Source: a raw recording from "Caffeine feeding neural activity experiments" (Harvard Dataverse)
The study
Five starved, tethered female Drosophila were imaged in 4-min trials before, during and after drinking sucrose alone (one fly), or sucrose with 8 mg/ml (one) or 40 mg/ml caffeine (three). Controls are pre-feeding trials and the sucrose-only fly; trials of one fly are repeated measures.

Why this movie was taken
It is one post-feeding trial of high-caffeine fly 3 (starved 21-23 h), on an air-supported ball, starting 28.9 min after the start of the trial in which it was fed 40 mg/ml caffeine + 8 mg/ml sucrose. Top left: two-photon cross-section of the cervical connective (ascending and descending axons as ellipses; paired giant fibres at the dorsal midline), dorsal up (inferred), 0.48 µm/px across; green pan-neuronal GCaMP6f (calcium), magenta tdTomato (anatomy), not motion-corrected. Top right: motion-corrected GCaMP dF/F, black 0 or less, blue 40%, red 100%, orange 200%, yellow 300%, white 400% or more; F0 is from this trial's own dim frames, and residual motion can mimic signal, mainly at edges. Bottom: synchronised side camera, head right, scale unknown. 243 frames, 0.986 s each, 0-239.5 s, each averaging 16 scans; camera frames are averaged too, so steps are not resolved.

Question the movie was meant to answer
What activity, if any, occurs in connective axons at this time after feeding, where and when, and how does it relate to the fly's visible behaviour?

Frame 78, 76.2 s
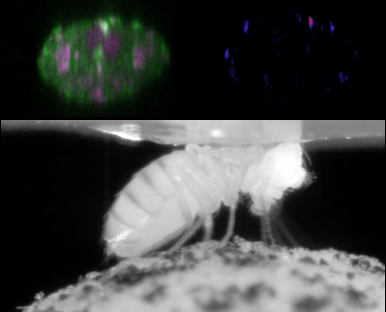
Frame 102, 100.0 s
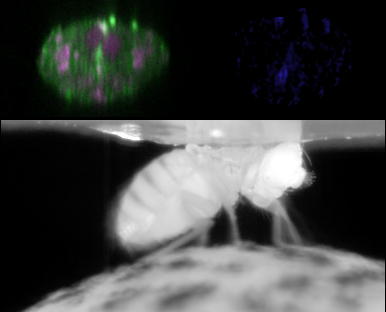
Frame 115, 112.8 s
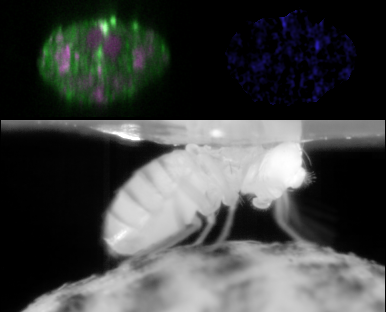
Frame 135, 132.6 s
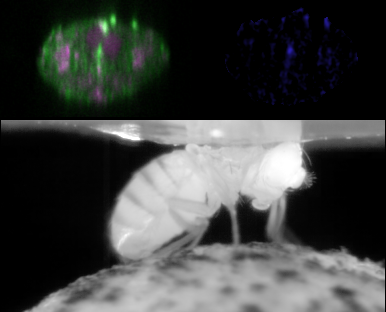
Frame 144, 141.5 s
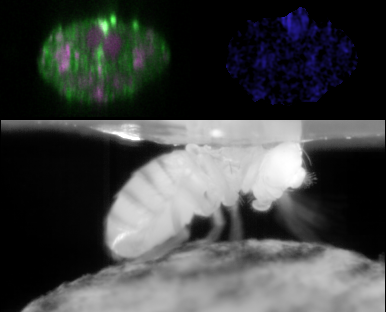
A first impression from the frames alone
Dorsal-midline calcium recurs about 2 s after mouthpart protrusion, including its two unexplained peaks in still stances. The summary treats the midline site as loosely linked to movement and leaves its still-stance peaks (77.2 and 215.7 s) unexplained. Lining up the notes shows a possible sequence: protrusion or margin flash at 75.2, 149.4, 157.4, 162.3, 180.1 and 213.8 s, then a midline rise at 77.2, 151.4, 159.3, 164.3, 182.1 and 215.7 s. Both still-stance peaks fall in this series. Weaker one-second versions follow margin patches at 200.9 and 206.8 s. The axons might report recovery or body state after a proboscis movement, or take part in the switch from mouthpart movement to foreleg rubbing or stepping. Rivals are tissue returning to focus after the proboscis displaces it, and chance, because the site is often active. The 235.5 s flash lacks a clear later rise, and I paired the events after seeing the data.

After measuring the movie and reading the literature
Midline nerve signal dips, then recovers, at protrusions
In one recording of one caffeine-fed fly, a bright spot in the neck nerve bundle dimmed at 7 of 8 mouthpart protrusions and then merely returned to its earlier level; no rise two seconds later was seen in three other recordings, and leg pauses and tissue movement account for part of the change.

Tests the claim needs, and those that failed: a rise at +2 must repeat, exceed the level before protrusion, survive tdTomato correction, and be specific. It did not repeat in 3 of 3 other trials scored, did not exceed the earlier level (+2 above -2 in 4 of 8), weakened to p=0.066 after tdTomato correction, and appeared in a neighbouring profile. Full-rate data, identified axons and further high-caffeine flies could not be examined.

The events themselves are real. The lobe under the head drops visibly, and an automatic camera score finds eight usable onsets. On average the midline GCaMP/tdTomato ratio is 6.3% up two frames before, 11.5% down at onset and 6.6% up two frames after. ROI and threshold do not matter. Across all lags, the dip is significant (p=0.004) and the peak is not (p=0.06). The dip lies below both sides in 7 of 8 events, but the value at +2 is above zero in only 5 of 8. Peaks are common: 45% of frames precede one within three frames.

Forelegs smear less at onset in 7 of 8 protrusions, and the midline follows foreleg smear (r=0.50; 0.29 after tdTomato removal). Foreleg pauses without protrusion give a dip in 13 of 17. The supposedly still frames 79 and 219 contain foreleg smear. Tissue motion contributes as well: GCaMP correlates with tdTomato at r=0.78 and margin patches flash at onset.

This account is incomplete. Removing foreleg smear and tdTomato together leaves a protrusion dip (-4.2%) and a +2 residual (+3.8%, pointwise p=0.031), while the pause dip disappears. Foreleg smear also correlates with tdTomato (0.47), so activity and motion cannot be separated.

In the same fly before feeding, 18 protrusions gave +2 of -0.028 ± 0.021 (p=0.90) and a dip in only 2; a +1 rise came with a 6.8% tdTomato rise. At 19 min, 2 of 8 showed a dip and +2 was not significant; in the sucrose fly, 7 of 23 and none.

Chen et al. already describe foreleg-active and proboscis-integrating ascending neurons; the source passages read report only connective-wide waves. What is left is an unrepeated dip with recovery in one trial. Cause and axon identity are untested.

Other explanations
Tissue displacement or focus alone (about 25%). For: midline GCaMP correlates with its own tdTomato, r=0.78; tdTomato dips at onset and rises slightly at +2 (p=0.048); tdTomato removal halves the dip and weakens +2; margin flashes at onset; tdTomato rises 6.8% at +1 before feeding. Against: GCaMP changes are about 3.5 times tdTomato's and a dip survives tdTomato correction. Bleed-through could make the correction too strong; unequal depth profiles could make it too weak. Neither can be tested here.

Chance alignment on a busy site (about 15%). For: pairing after the fact, all-lag p=0.06, 45% base rate, no repeat. Against: p=0.004 pointwise with automatic events; the dip passes the all-lag test (p=0.004).

Axons reporting proboscis recovery or body state, or a behavioural switch (about 5%). For: corrected +2 residual +3.8%, pointwise p=0.031. Against: 5 of 8 events, no repeat in 3 trials, neighbour rises too. A caffeine-dependent version cannot be excluded from one trial.

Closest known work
Nearest: PMC10076225, Chen et al. 2023 (opened in part). Same: two-photon GCaMP6f/tdTomato of the thoracic connective; foreleg ascending neurons active in walking, pushing and grooming; PE-ANs that ramp over proboscis-extension trains (window over 10 s). Differs: sparse identified lines; no 2-s post-protrusion rise or protrusion dip in the passages read. Left as new here: only an unrepeated dip at 7 of 8 protrusions in one trial, of unknown cause.

PMC9605690, Aymanns et al. 2022 (opened by keyword): connective population imaging; walking DNs throughout dorsal connective, rest-encoding DNs medial near giant fibres. Differs: descending neurons only; no proboscis analysis in returned passages.

PMC9411199 (opened by keyword): source paper, whole-connective waves.

PMC6197219 (opened by keyword): related connective imaging; returned passages do not discuss proboscis.

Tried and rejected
The 2-s rule as a general property of the site: rejected by 18 pre-feeding protrusions. Foreleg pause as the whole explanation: rejected, a protrusion dip survives foreleg plus tdTomato correction. Ball movement as main driver: weaker (sharpness r=-0.29, ball change r=0.23). ROI or threshold choice: rejected. Whole-connective brightening at +2: not significant (p=0.28).

Data handling: each frame averages 16 scans over 0.986 s, so '2 s' is two bins and the order within a second is unresolved; averaging could blend a brief displacement into a dip, but would not by itself align it to the camera. Raw midline GCaMP is about 7% clipped, flattening peaks. Displayed dF/F has a masked edge and approximate colour decoding, so raw channels were used; they are a single plane, rigidly realigned by me, and out-of-plane motion is not corrected. Cannot be run here: full-rate data, identified axons, limb tracking, blind second scorer, more high-caffeine flies.

